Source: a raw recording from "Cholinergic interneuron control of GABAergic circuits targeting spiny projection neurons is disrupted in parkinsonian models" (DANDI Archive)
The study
The authors compare control mice and Parkinson's disease model mice to ask how striatal cholinergic interneurons, which release acetylcholine, act on the GABAergic interneurons that regulate spiny projection neurons.

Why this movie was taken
It is one of many repeated trials made to measure electrically evoked acetylcholine release in both groups; it was not chosen for what it shows. This is a control male C57BL/6 mouse (mouse 2, slice 2, field 3, trial 1), 280 µm sagittal live slice, two-photon imaging at 920 nm. GRAB-ACh3.0, a membrane sensor, brightens when it binds extracellular acetylcholine. Left: fluorescence, fixed contrast set for this movie. Right: dF/F against the 3 s before the pulse, from -20% (black) to +150% (white), the same scale in every clip. The field is a disc 50 µm across; black corners and central dot are unscanned. There are 134 frames, about 0.05 s apart, from 0 to 6.833 s. A single pulse from a bipolar electrode outside the field is logged at 4.95 s, so under 2 s follow it. Smoothing over three frames and in space blurs timing and fine detail; fine flicker is photon noise; motion and bleaching are uncorrected. Any drug in this trial is not stated.

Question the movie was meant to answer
Does the sensor signal change around the electrical pulse, and if so when, where and for how long?

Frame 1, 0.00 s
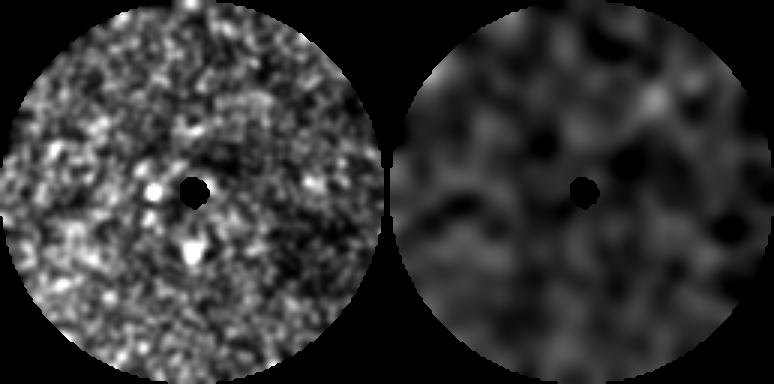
The tissue is living dorsal or ventral striatum (the subregion is not stated), seen as a 50 µm patch of neuropil where cell membranes carry GRAB-ACh3.0. Cholinergic interneurons are only a small fraction of striatal neurons, but their axons branch so densely (PMC8878708) that a patch this small probably contains many release sites. From other work, these cells often fire spontaneously in slices. Their acetylcholine acts on nicotinic receptors on some GABAergic interneurons and dopamine axons, and on muscarinic receptors, including autoreceptors that restrain release, while acetylcholinesterase clears it quickly. The pulse at 4.95 s should excite local axons, cholinergic ones among them, and the sensor will report how much acetylcholine reaches these membranes and how long it persists.

For now the slice is unstimulated. The sensor gives a patchy resting glow with no clearly outlined cell; the dimmer area on one side may be a soma or vessel lacking sensor membrane, and the few bright spots could be sensor-rich membrane or autofluorescent granules. dF/F averages about 8% above the prepulse reference, an offset shared by the field, and the small brighter patch in the close-up is no larger than photon noise could make in one frame. Resting brightness may include tonic acetylcholine, but it cannot be separated here from unbound-sensor fluorescence.

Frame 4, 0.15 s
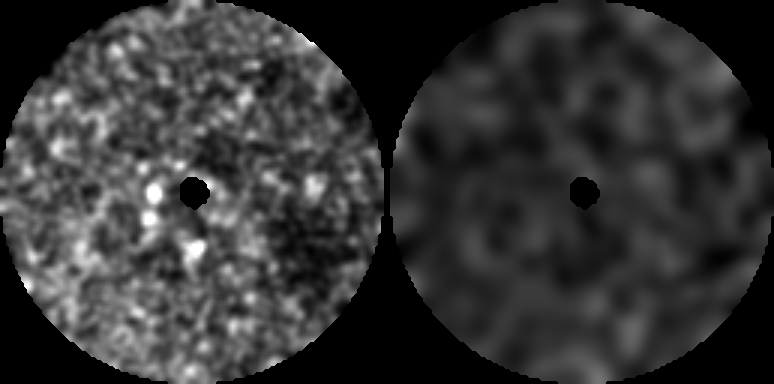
The unstimulated neuropil shows no detectable acetylcholine release over these 0.15 s: the faint dF/F patches form and dissolve in different places from frame to frame, and no site brightens and holds. The whole field sits about 8-11% above the prepulse reference, evenly enough to reflect the brightness of freshly illuminated sensor rather than release at particular sites, although a higher acetylcholine tone cannot be excluded. The brighter patch at the start has faded by 0.15 s, which supports reading it as photon noise. From other work, acetylcholine takes hundreds of milliseconds to unbind from this sensor, so a real transient should fade more slowly and stay in place.

The few bright spots near the centre and the dim area beside them keep their positions, so they are probably fixed structures, such as sensor-rich membrane or granules and a soma or vessel, rather than sites of release. Spontaneous firing of cholinergic axons cannot be excluded. Acetylcholinesterase may keep any such release too small or too local to rise above the noise, and a steady tonic level would be hidden in the baseline.

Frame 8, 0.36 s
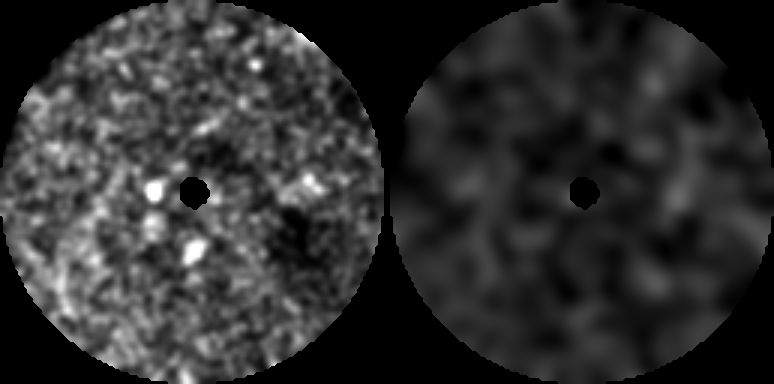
The unstimulated neuropil still shows no convincing acetylcholine release. The resting GRAB-ACh3.0 glow sinks across the field, from about 10% to about 4% above the prepulse reference, as expected if illumination bleaches or photoswitches some sensor; a fall in tonic acetylcholine would look the same. The best candidate for a spontaneous local event is a small patch beside the dim area, where dF/F brightens from about 0.26 s, is strongest at 0.31 s and is still visible at 0.36 s. A cholinergic varicosity firing on its own could produce such a spot. However, the rise is barely above the surrounding flicker, and three-frame smoothing can stretch a single noisy frame over about this long. If the sensor had bound acetylcholine there, the patch should stay in place and decay over the next few hundred milliseconds.

The larger bright spots and the dim area hold their positions, supporting fixed structures. One spot near the centre has dimmed and a small one elsewhere has become clearer; noise or a slight focus shift explains this as well as any change in acetylcholine.

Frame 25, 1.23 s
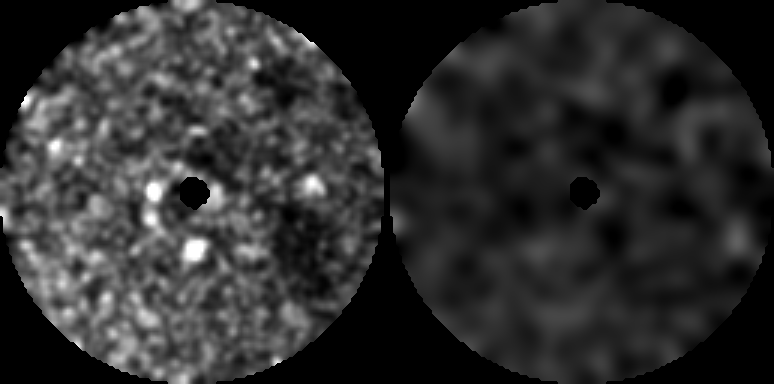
The neuropil remains at rest, with no acetylcholine release standing out from the noise between 0.36 and 1.23 s. The candidate spontaneous event beside the dim area is already gone at 0.51 s and does not return. Sensor that had bound acetylcholine would probably have faded more gradually in place, so noise is now the better reading. Later faint dF/F patches, such as one beside the unscanned centre at 1.08 s and one near the field edge at 1.23 s, fade within a frame or two. A shared rise of only 3-4% at 0.57-0.62 s is too small and brief to assign to release.

The dF/F reference is taken from about 1.95 to 4.95 s. The field average has fallen from roughly 10% above that level in the first 0.2 s to about 3% above it by 1.23 s. Other control fields recorded the same way also start about 8% high and sink, so bleaching or photoswitching of the sensor at the start of scanning is the likeliest cause, though a fall in acetylcholine tone cannot be ruled out. Cholinergic axons may still be firing, with acetylcholinesterase and sparse, small releases keeping the signal below detection. The main bright spots and the dim area stay put, as fixed structures would.

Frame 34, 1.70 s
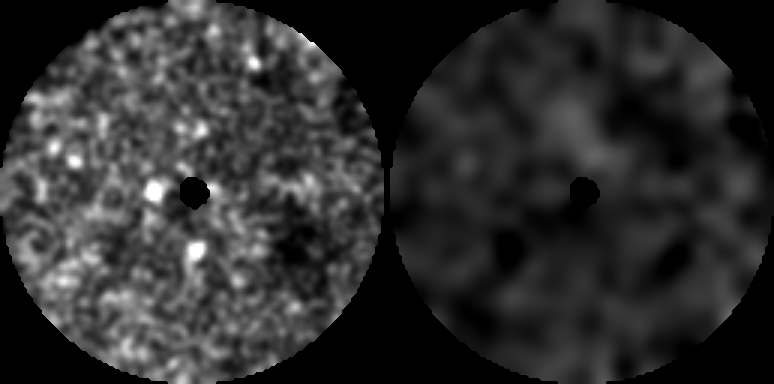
The unstimulated neuropil still shows no clear acetylcholine release from 1.23 to 1.70 s: GRAB-ACh3.0 stays near its resting level, with no rise shared across the field. The small patch near the edge at 1.23 s is gone by 1.34 s, and another beside the dim area at 1.39 s is gone by 1.44 s. Both vanish faster than bound sensor would be expected to fade, so they are probably noise. At 1.70 s a broader faint patch lies next to the unscanned centre, with only a hint of it at 1.64 s. It could be a weak spontaneous release, but only persistence in place would support that.

Not all the bright spots are as stable as I said earlier: the lower of the pair beside the centre fades by about 1.6 s, while the other and the one below the centre remain. A slight focus shift or a moving granule could explain this. Loss of acetylcholine is less likely, because the surrounding membrane does not dim with it.

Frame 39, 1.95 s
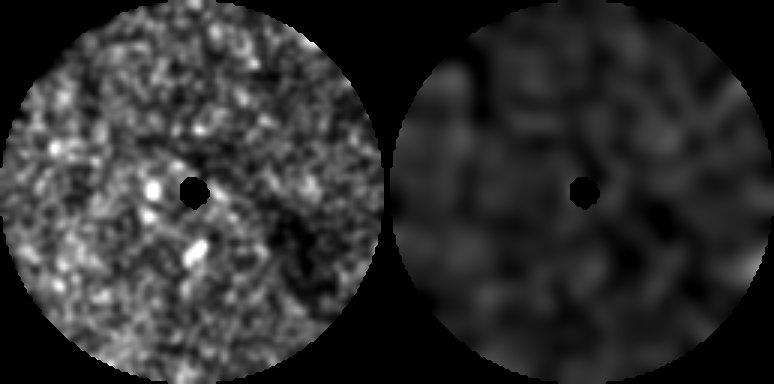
The neuropil remains at rest, with no sustained or field-wide rise in acetylcholine between 1.70 and 1.95 s. The weak candidate beside the unscanned centre shrinks by 1.75 s and is essentially gone by 1.80 s. Because bound GRAB-ACh3.0 should fade more slowly, noise is the better reading. Another faint patch, just above the dim area, is clearest at 1.80-1.85 s and has mostly dissolved by 1.95 s. It coincides with a small bright feature in the sensor fluorescence, so a brief local release is possible, but a structure shifting in focus fits as well. A patch at the field edge strengthens by 1.95 s, where slight tissue movement could easily mimic release.

The lower spot of the central pair has reappeared, so its earlier fading was not a lasting loss. Meanwhile the spot below the centre looks more elongated and the dim area more sharply bounded, which probably reflects small tissue or focus movement rather than acetylcholine signalling.

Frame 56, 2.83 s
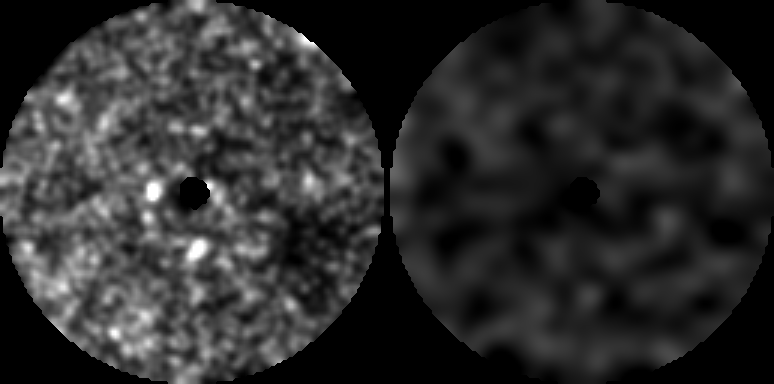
The unstimulated neuropil stays at rest from 1.95 to 2.83 s, with no field-wide or lasting rise in acetylcholine. The edge patch present at 1.95 s is gone by 2.11 s, too soon for bound GRAB-ACh3.0 to have faded gradually, so noise or slight movement explains it better than release. A broad faint patch beside the unscanned centre at 2.36 s also fails to persist. Weak brightening recurs at the field edge beyond the dim area from 2.36 to 2.67 s, but it shifts along the border and is gone by 2.83 s, which fits edge noise or movement better than a fixed release site.

These frames now fall within the dF/F reference window, so an average near zero is partly built in; only departures from it are informative. Spontaneous cholinergic firing may continue below detection. The main bright spots and the dim area persist, while the lower spot of the central pair again fades and returns without a matching change in nearby membrane.

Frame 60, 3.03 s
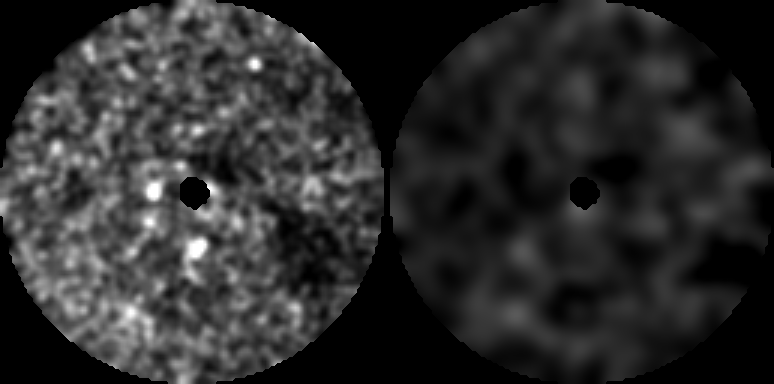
The unstimulated neuropil still shows no clear acetylcholine release between 2.83 and 3.03 s. The best local candidate borders the dim area on its side toward the centre of the field: dF/F there brightens from 2.93 s, peaks at 2.98 s and is already weaker at 3.03 s. A spontaneously firing cholinergic varicosity could do this, but smoothing alone could stretch a noisy frame over the same time.

The dim area itself darkens over the same frames, as does a strip beside the unscanned centre. Brightening next to darkening suggests that a sensor-poor soma or vessel has shifted slightly in position or focus, since released acetylcholine should only raise the signal. A faint thread near the upper bright spot at 2.93-2.98 s, largely lost by 3.03 s, could be a neurite passing through focus or chance alignment of noise. The main bright spots stay in place. If the candidate persists at the same site, release becomes more plausible.

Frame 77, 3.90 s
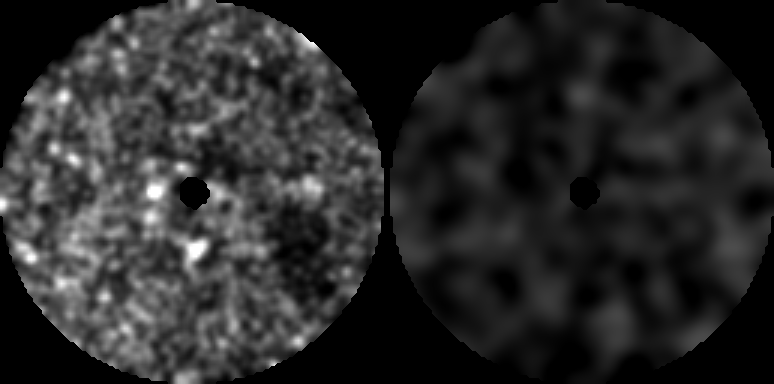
The unstimulated neuropil stays at rest from 3.03 to 3.90 s, with no field-wide or lasting rise in acetylcholine. The candidate bordering the dim area is no longer distinct by 3.19 s and does not return at that site, so noise or a small shift of that structure now explains it better than release from a varicosity.

Dark dF/F patches, such as the pair near the unscanned centre at 3.19 s, come and go as quickly as the bright ones. Release could not produce this darkening, so it shows how much the signal flickers without any release. Cholinergic axons may still be firing, but any acetylcholine they release is too little or too local to exceed this flicker.

The main bright spots stay in place while the one below the centre changes shape, and the dim area looks better defined at 3.90 s than at 3.49 s. Slight focus change or noise probably explains both, since nearby membrane shows no matching signal.

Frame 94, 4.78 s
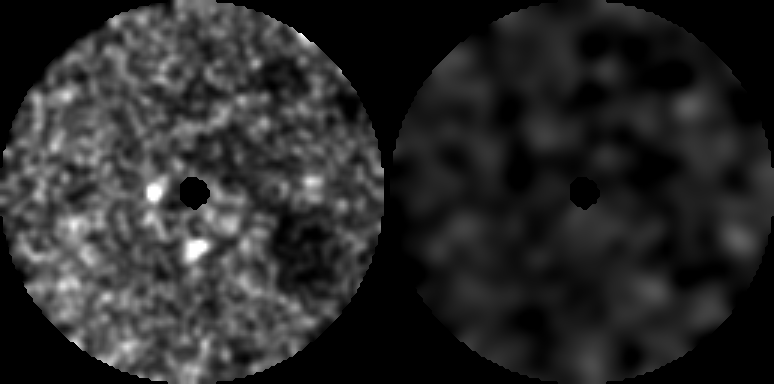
The unstimulated neuropil stays at rest from 3.90 to 4.78 s, with no field-wide or lasting rise in acetylcholine, so it should enter the pulse, about 0.17 s away, from a flat though noisy baseline. The most noticeable dF/F brightening, at 4.21 s, lies over the dim, presumably sensor-poor area, which looks less distinct at that moment, and it is gone by 4.32 s. A small shift or noise there would be exaggerated by dividing by low resting fluorescence, so release is the weaker reading.

Weak brightening recurs beyond the dim area near the field edge at 4.47, 4.62 and 4.78 s, but it changes position each time, as it did around 2.5 s. A repeatedly active cholinergic varicosity should brighten one fixed site, so noise or movement along that border fits better. The lower spot of the central pair fades again by 4.78 s without dimming of nearby membrane, while the other main spots persist.

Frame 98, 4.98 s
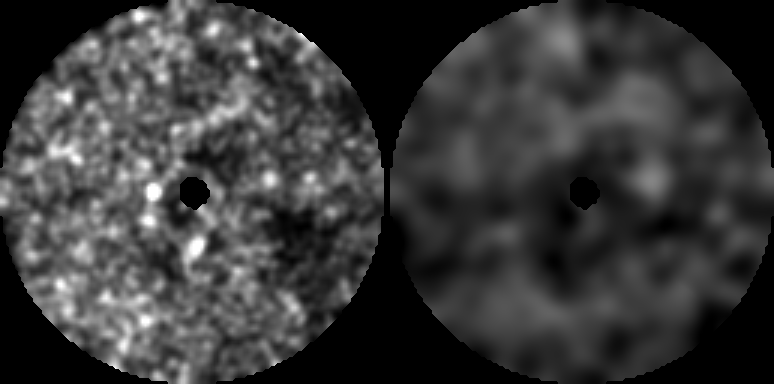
Acetylcholine is beginning to reach these membranes. At 4.98 s, about 0.03 s after the pulse, GRAB-ACh3.0 averages about 16% above its prepulse level across the field, while the resting average fluctuated by only about 1%. This is the first rise shared across so much of the neuropil. The pulse would drive action potentials in cholinergic axons, and calcium entry at their varicosities would trigger vesicle fusion faster than acetylcholinesterase can clear the transmitter.

The rise is uneven: it is strongest at a spot beside the unscanned centre on the side of the dim area, at another near the field edge away from the dim area, and in an arc of neuropil between them. The dim, sensor-poor area and tissue just below the centre change little. A stray flash of light would add equally to dim and bright places, so this pattern fits sensor binding better. Clustered release sites or uneven sensor expression could shape it, and single patches still include noise.

The average rise of about 6% at 4.93 s need not precede the pulse, because smoothing borrows from the next frame. A patch at the border beyond the dim area was already present from 4.73 s, so it is not a response. The main spots hold position, which argues against a large movement; persistence would strengthen the case for release.

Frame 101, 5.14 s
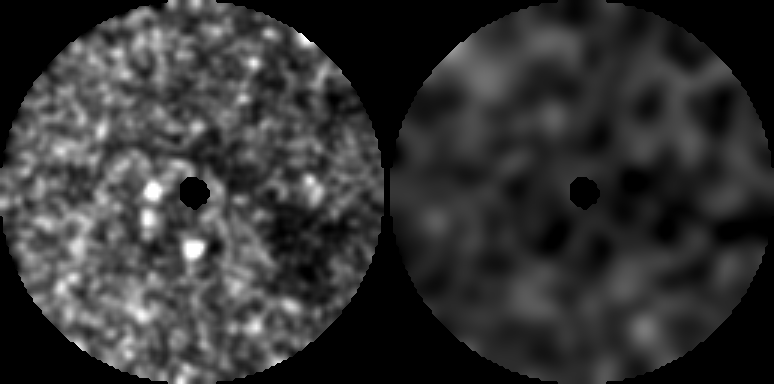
The evoked acetylcholine signal reaches its peak and starts to fade. GRAB-ACh3.0 averages about 18% above its prepulse level at 5.03 s, with most of the neuropil brightened, then falls to about 13% at 5.09 s and 10% at 5.14 s. Roughly half of the response therefore still remains 0.19 s after the pulse, even though single patches are hard to tell from flicker by eye. A near-synchronous volley in cholinergic axons would release acetylcholine within milliseconds; acetylcholinesterase then hydrolyses it while the sensor unbinds, so the signal peaks within about 0.1 s and fades more slowly than it rose. A stimulus artefact of one frame would be gone after smoothing by 5.09 s, and the tissue has shifted by only about 0.1 µm, so neither explains the tail.

The response remains patchy. The spot beside the unscanned centre is still bright at 5.03 s but gone by 5.09 s, so its contribution may be partly noise. Neuropil near the edge away from the dim area stays bright from 5.03 to 5.14 s, and a separate patch near another edge keeps brightening to 5.14 s. Such sites could lie close to active varicosities, although sensor density and noise also shape the pattern.

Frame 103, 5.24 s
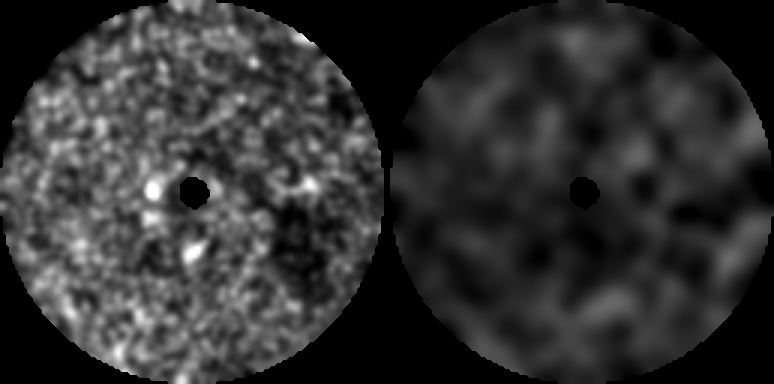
The evoked acetylcholine signal is still fading across the neuropil. GRAB-ACh3.0 averages about 8% above its prepulse level at 5.19 s and 7% at 5.24 s, some seven times the usual fluctuation of the field average. This tail, 0.24-0.29 s after the pulse, is what gradual sensor unbinding and clearance by acetylcholinesterase should leave. In other striatal slices, single-pulse GRAB-ACh3.0 signals last longer when acetylcholinesterase is inhibited (PMC13449880).

The fading is uneven. Neuropil near the edge away from the dim area keeps a raised patch at 5.19 s and weakens by 5.24 s, as does the late-brightening patch near another edge. One patch between the unscanned centre and the upper neuropil sharpens at 5.19 s from a faint precursor and remains at 5.24 s; lingering acetylcholine, a separate spontaneous release or noise stretched by smoothing could each do this. Brightening beyond the dim area at 5.24 s lies along a border where flicker was already common before the pulse.

The response is modest, so the pulse may have recruited only some of the local cholinergic axons, or sensor expression or an unstated drug may have limited it. The main bright spots remain in place, so a large tissue shift is unlikely to be producing the signal.

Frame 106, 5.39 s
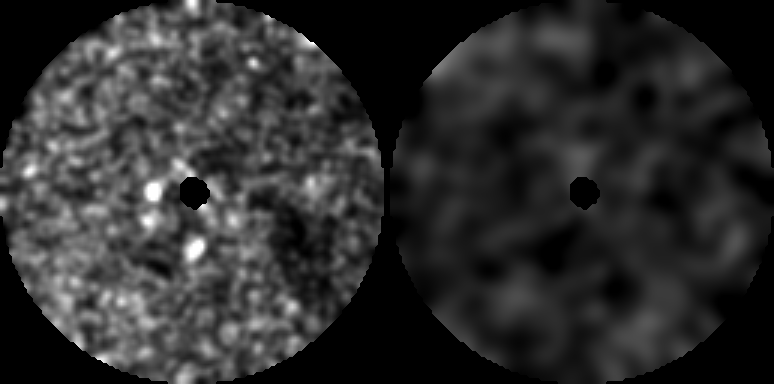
The evoked acetylcholine signal declines toward rest 0.34-0.44 s after the pulse. The field average of GRAB-ACh3.0 falls from about 6% above its prepulse level at 5.29 s to 4% at 5.34 s and 2% at 5.39 s, continuing one smooth decay. By now most acetylcholine has probably been cleared, with sensor unbinding helping to set the pace of the fall.

The strongest local signal lies beyond the dim area near the field edge: the brightening seen there at 5.24 s becomes compact and strongest at 5.29 s, holds nearly the same place at 5.34 s and is clearly weaker by 5.39 s. It outlasts most earlier flicker, so a late or spontaneous release from a cholinergic varicosity is possible. However, it peaks about 0.3 s after the pulse, whereas directly evoked release should start within milliseconds, and resting fluorescence is low there, which exaggerates noise in dF/F. Slight movement along this unreliable border remains at least as likely.

The patch above the unscanned centre has faded from 5.29 s. New brightening at the opposite upper edge, at 5.34-5.39 s, needs to persist before it counts.

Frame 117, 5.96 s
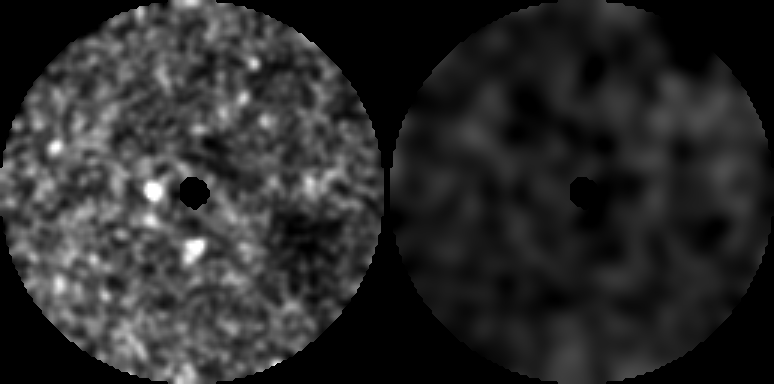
The evoked acetylcholine signal ends and the neuropil returns to rest. GRAB-ACh3.0 still averages about 2% above its prepulse level at 5.45-5.50 s, is indistinguishable from it by about 5.55-5.60 s and stays there to 5.96 s. The whole response has therefore lasted roughly half a second, fading with a time constant of about 0.3 s, with no delayed second wave. Clearance by acetylcholinesterase together with sensor unbinding explains the return; this signal cannot say which sets the pace. The upper-edge brightening seen at 5.39 s has faded by 5.50 s and does not hold, so it does not count as a separate event.

The border beyond the dim area remains the main local site of interest: a compact patch from 5.70 to 5.86 s lies within about 1-2 µm of the 5.29-5.34 s one, and is gone by 5.96 s. A cholinergic varicosity firing repeatedly could do this. However, the membrane there is dim, dF/F is noisy, and earlier brightening appeared at several places along this border, so noise or movement still fits at least as well.

A small spot on the opposite side of the field is visible from 5.60 to 5.96 s. Without a clear dF/F rise spreading around it, it is probably a granule or membrane coming into focus.

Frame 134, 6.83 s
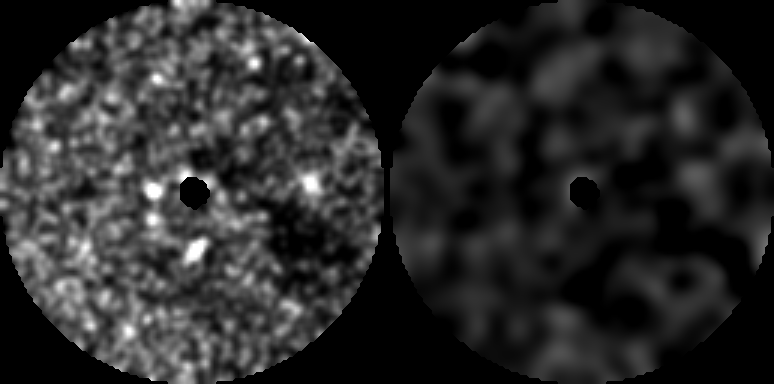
The neuropil ends the recording at rest, without a delayed or second acetylcholine transient: from 1.01 to 1.88 s after the pulse, GRAB-ACh3.0 drifts only a few percent below its average prepulse level. That slow sinking resembles the decline already present before the pulse, so continued bleaching explains it better than a fall in acetylcholine tone. A patch beside the unscanned centre at 6.11 s is gone by 6.27 s, so it is probably noise.

At 6.83 s, a spot beside the dim area, already visible at 6.68 s, brightens with a local dF/F rise. A late spontaneous release is possible, but the dim area darkens at the same time, so a slight shift in focus fits better, and the recording ends before persistence can be tested. The final frame is also noisier overall, perhaps because smoothing has no later frame to use.

The shared rise after the pulse therefore remains the one clear acetylcholine response: it peaked at about 18%, faded over about half a second and left no lasting change. Its quick, complete return suggests that one pulse raised acetylcholine only briefly around these membranes. How many cholinergic axons were recruited, and whether sensor expression or an unstated drug limited the size, cannot be told from this trial.

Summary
In the striatum, sparse cholinergic interneurons supply dense axons. A pulse that excites these axons should open calcium channels in their varicosities, release acetylcholine and brighten GRAB-ACh3.0 on nearby membrane until acetylcholinesterase clears the transmitter and the sensor unbinds.

From 0 to 4.88 s the neuropil showed no convincing release. Resting fluorescence began about 10% high and sank, mostly within the first second, probably through bleaching or photoswitching, as in other control fields. Local dF/F patches came and went, mostly within 0.1-0.2 s, and dark patches flickered just as fast. Just after the pulse, sensor fluorescence rose across much of the field, averaging about 16% at 4.98 s and peaking near 18% at 5.03 s. It then decayed smoothly, to about 10% at 5.14 s, 7% at 5.24 s and 2% at 5.39 s, and was at baseline by about 5.55-5.60 s. No second or delayed transient followed. Compact brightenings beyond the dim area at 5.29-5.34 s and 5.70-5.86 s were brief and lay along a noisy border where flicker had occurred before.

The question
Yes: the sensor signal rises with the pulse. The field average leaves its baseline, which fluctuates by about 1%, in the first frame after the pulse, peaks within about 0.1 s, and fades with a time constant of about 0.3 s, so the response lasts roughly half a second. Smoothing blurs the onset by about a frame, which explains the small rise labelled 4.93 s. The signal is spread over most of the neuropil but uneven: it is strong away from the dim area and in several patches, and weak in the dim area, around the bright spots and just below the centre. Single frames hide the tail because local noise is as large as the mean response; averaging over the field reveals it. A one-frame electrical artefact would not leave such a tail, stray light would not spare the dimmest tissue, and the tissue moved by only about 0.1 µm, so released acetylcholine is the best explanation. Another field from the same mouse gave a response of nearly the same size and time course, and a control field from a different mouse gave about 60% with a similar decay. This trial contains no block of action potentials or of the sensor, and any drug is unstated, so the pharmacological proof must come from elsewhere. Why this response is smaller than the other mouse's (fewer axons recruited, less sensor, a drug) cannot be told, and no single release site can be named with confidence.

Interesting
1. The dim area is about 10 µm wide, suits a soma or capillary, and barely responds to the pulse, as a sensor-poor structure should. A site beyond it brightens at 5.29-5.34 s and again nearby at 5.70-5.86 s. A varicosity firing repeatedly could do this, but noise or movement along a dim border is at least as likely. Confidence in release is low. Motion correction, a cell or vessel dye, and acetylcholinesterase inhibition, which prolongs evoked GRAB-ACh3.0 signals in striatal slices (PMC13449880), would test this.

2. The main bright spots beside and below the centre show little or no dF/F rise while the neuropil as a whole averages about 18%. They are therefore more likely autofluorescent granules than membrane rich in working sensor (moderate confidence; the two brightest are saturated in the fluorescence view, so only dF/F can be used). Emission spectra, unlabelled slices and bath-applied acetylcholine would separate these, since only functional sensor should brighten.

3. The lower spot of the central pair repeatedly fades and returns, before and after the pulse, without matching change in nearby membrane. Focus shift or noise is likeliest; a moving organelle is possible; local acetylcholine is unlikely. A fast z-stack or a second, acetylcholine-insensitive label would tell, and a muscarinic antagonist that blocks the sensor should abolish the evoked rise but leave non-sensor fluctuations unchanged.

